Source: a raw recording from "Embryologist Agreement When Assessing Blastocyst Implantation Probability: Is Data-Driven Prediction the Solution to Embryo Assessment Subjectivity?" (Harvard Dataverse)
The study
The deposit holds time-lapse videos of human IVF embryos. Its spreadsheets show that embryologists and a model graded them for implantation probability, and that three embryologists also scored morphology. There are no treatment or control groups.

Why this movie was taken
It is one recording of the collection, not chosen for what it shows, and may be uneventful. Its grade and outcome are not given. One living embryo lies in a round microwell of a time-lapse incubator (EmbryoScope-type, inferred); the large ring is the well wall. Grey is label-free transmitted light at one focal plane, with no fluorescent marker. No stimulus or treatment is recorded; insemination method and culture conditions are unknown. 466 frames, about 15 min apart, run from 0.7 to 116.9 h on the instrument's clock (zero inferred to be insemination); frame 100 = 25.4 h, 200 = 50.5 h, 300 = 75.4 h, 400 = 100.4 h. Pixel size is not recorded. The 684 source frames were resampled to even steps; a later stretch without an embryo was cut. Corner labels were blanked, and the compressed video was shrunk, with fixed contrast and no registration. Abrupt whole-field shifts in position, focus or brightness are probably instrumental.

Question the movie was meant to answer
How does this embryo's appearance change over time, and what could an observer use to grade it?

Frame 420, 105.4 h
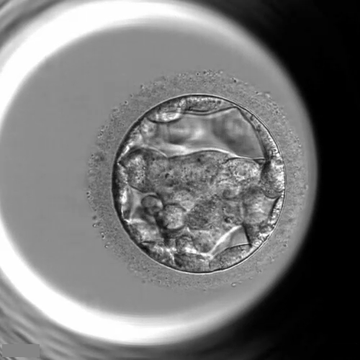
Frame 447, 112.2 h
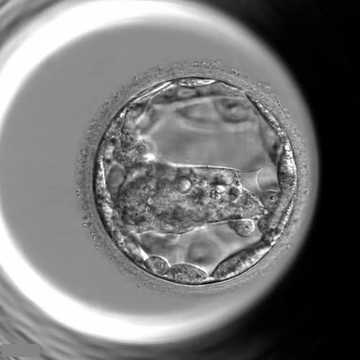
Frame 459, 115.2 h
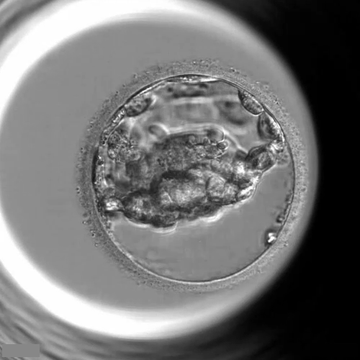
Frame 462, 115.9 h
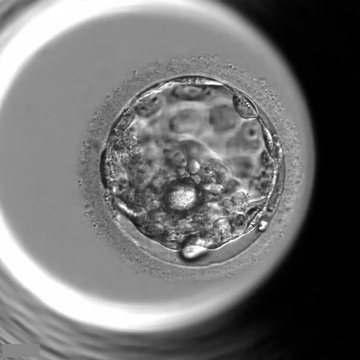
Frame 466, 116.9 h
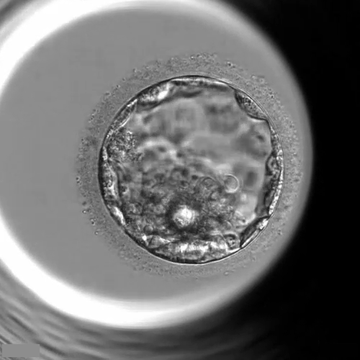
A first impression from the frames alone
Bridge across the cavity thins and the cavities rebalance before the deep collapse. Seen: at 110.2-113.4 h the inner cell band narrows to a drawn-out bridge joined to the opposite trophectoderm. Between 112.2 and 113.4 h the upper cavity deepens, the band sits lower and the lower cavity narrows. The notes record sagging from about 114 h at full outer width, and the lower wall peels off by 115.2 h. Inference: the collapse may have had a precursor of an hour or more, with fluid shifting between cavities or the tether yielding and tearing its trophectoderm anchor. Strands between inner cells and mural trophectoderm are known in human blastocysts. A link between strand failure and collapse is a guess from one event.

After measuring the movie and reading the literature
Tissue bridge thins, thickens again, then blastocyst collapses
In one human blastocyst the band of inner cells stretched into a thin bridge and settled lower, but the attachment looked broad again for about an hour and was still joined when the embryo suddenly collapsed, so a snapping tether is not supported as the cause, although one embryo in one focal plane cannot rule it out.

The tests that would settle cause could not be run: there is one focal plane, no frame between 458 and 459, and no second embryo with a matching band. What follows is one event.

In this human blastocyst the inner cells form a band across the cavity. The first reader saw its right end draw out to a bridge, the band sink, and a deep collapse follow, and guessed that the tether had yielded or torn its anchor.

The shape changes are seen. Near the right wall the neck is about 35-38 px high until about 112.5 h, and its top strand is about 14 px at 113.0-113.7 h. Other cells lie just below that strand, so the whole attachment may have thinned less. The band's upper edge descends from y about 147 to 183 between 110.5 and about 114 h while the midline hardly moves, and the gap below shrinks from about 44-50 to 23 px. The embryo did not rotate.

The order does not favour a failing tether. From about 114.0 h the anchor is a broad junction of rounded cells, 30-40 px high, until the last frame before collapse. Part of that may be cells moving into focus. The outline keeps growing, to 38,794 px at frame 457. In the first collapsed frame the band's right end is still joined to trophectoderm; a frame later a bleb projects through the lower wall, away from the bridge. Where the wall leaked is untested, and the peeled region includes the lower right wall near the anchor.

The sinking is not a precursor of an hour: it starts over four hours before and levels off before the collapse. Part of the narrowing is wall cells bulging inward. Fluid transfer was not measured: the cavity areas were too noisy, and the two spaces may be one cavity around the band.

Counts are small. Of three shrinkage events in this embryo, one followed a drawn-out bridge; the two others, earlier and smaller, did not. None of three other movies shows thinning before a deep collapse. HKHG_427 contracts early with no bridge in view; KOHP_1370 shows no collapse. FFDW_73 loses a tapered link without deep collapse, though its hatching bulge shrinks briefly while the link thins, which is ambiguous.

The nearest paper opened, PMC10366360, reports strings as common and cites Ebner et al. 2020, whose title associates strings with collapse. That paper was not available and may hold this sequence. The source record does not discuss it.

Verdict: real remodelling in one embryo, no support for a causal tether, cause of collapse unknown.

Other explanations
1. Tether yields and tears its trophectoderm anchor (first reader): about 8%. For: strand thinnest about 1.5-2.2 h before collapse; nearby wall peels. Against: attachment broad again for about 1 h, expansion continued, band end still joined at 459, 2 of 3 shrinkages without a bridge.

2. Bridge changes and wall failure share a cause, such as cell division or rounding in the lower and right wall: about 8%. For: lower wall cells bulge from about 446 and round cells fill the anchor at 454-458. Against: no nuclear view; no leak site located.

3. Apparent thinning is mainly the band moving through the focal plane: about 4%. For: one plane only; cells lie below the strand. Against: far-wall cells keep their place; strand edges are sharp in 450-453.

Within the main reading, the trigger may be pressure at maximum size, junction weakness or something else; these cannot be separated. Splicing or repeated frames are not supported.

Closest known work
Nearest opened: PMC10366360 (passages). Same: time-lapse of human blastocysts with strings between inner cells and mural trophectoderm (81.2% of embryos; 24.3% of string-positive blastocysts had thick ones); notes that Ebner et al. studied strings and collapse. Differs: does not itself study collapse or follow one strand up to it.

PMC9366165 (passages): strings in 79.08% of cycles; filopodia said to extend and retract with cell division; no strand failure before collapse in passages read.

PMC6993169 (passages): defines collapse and contraction, discusses gap junctions; no strand in passages returned. PMC10546075 and PMC11247853 (passages): collapse as prognostic marker, mechanism unclear; no tether in passages returned.

Not opened, no PMC copy found: Ebner et al. 2020, Reprod Biomed Online 40:191-199, known only from its title and citations; the title states an association of strings with spontaneous collapse. It may contain this sequence.

Left as new: at most the order thin strand, broad anchor, collapse in one embryo, untested as a pattern.

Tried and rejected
Needed and not possible here: other focal planes (only one deposited view); strand-thinning versus collapse across many of the 143 recordings (three others available, none with a matching band); strand cutting with leak imaging; faster frames at 458-459.

Tried and dropped: circle fit to follow a column at fixed distance from the right wall (fits jumped); texture threshold for cavity areas (values jumped as regions merged), so no cavity area supports or refutes rebalancing and only edge positions at one column are used. Outline area worked in the main movie to frame 457, failed in HKHG_427 and gave isolated failures in the other two; those movies were judged by eye from sampled frames. Searches for the source paper, Ebner 2020 and collapse mechanics did not return those papers.

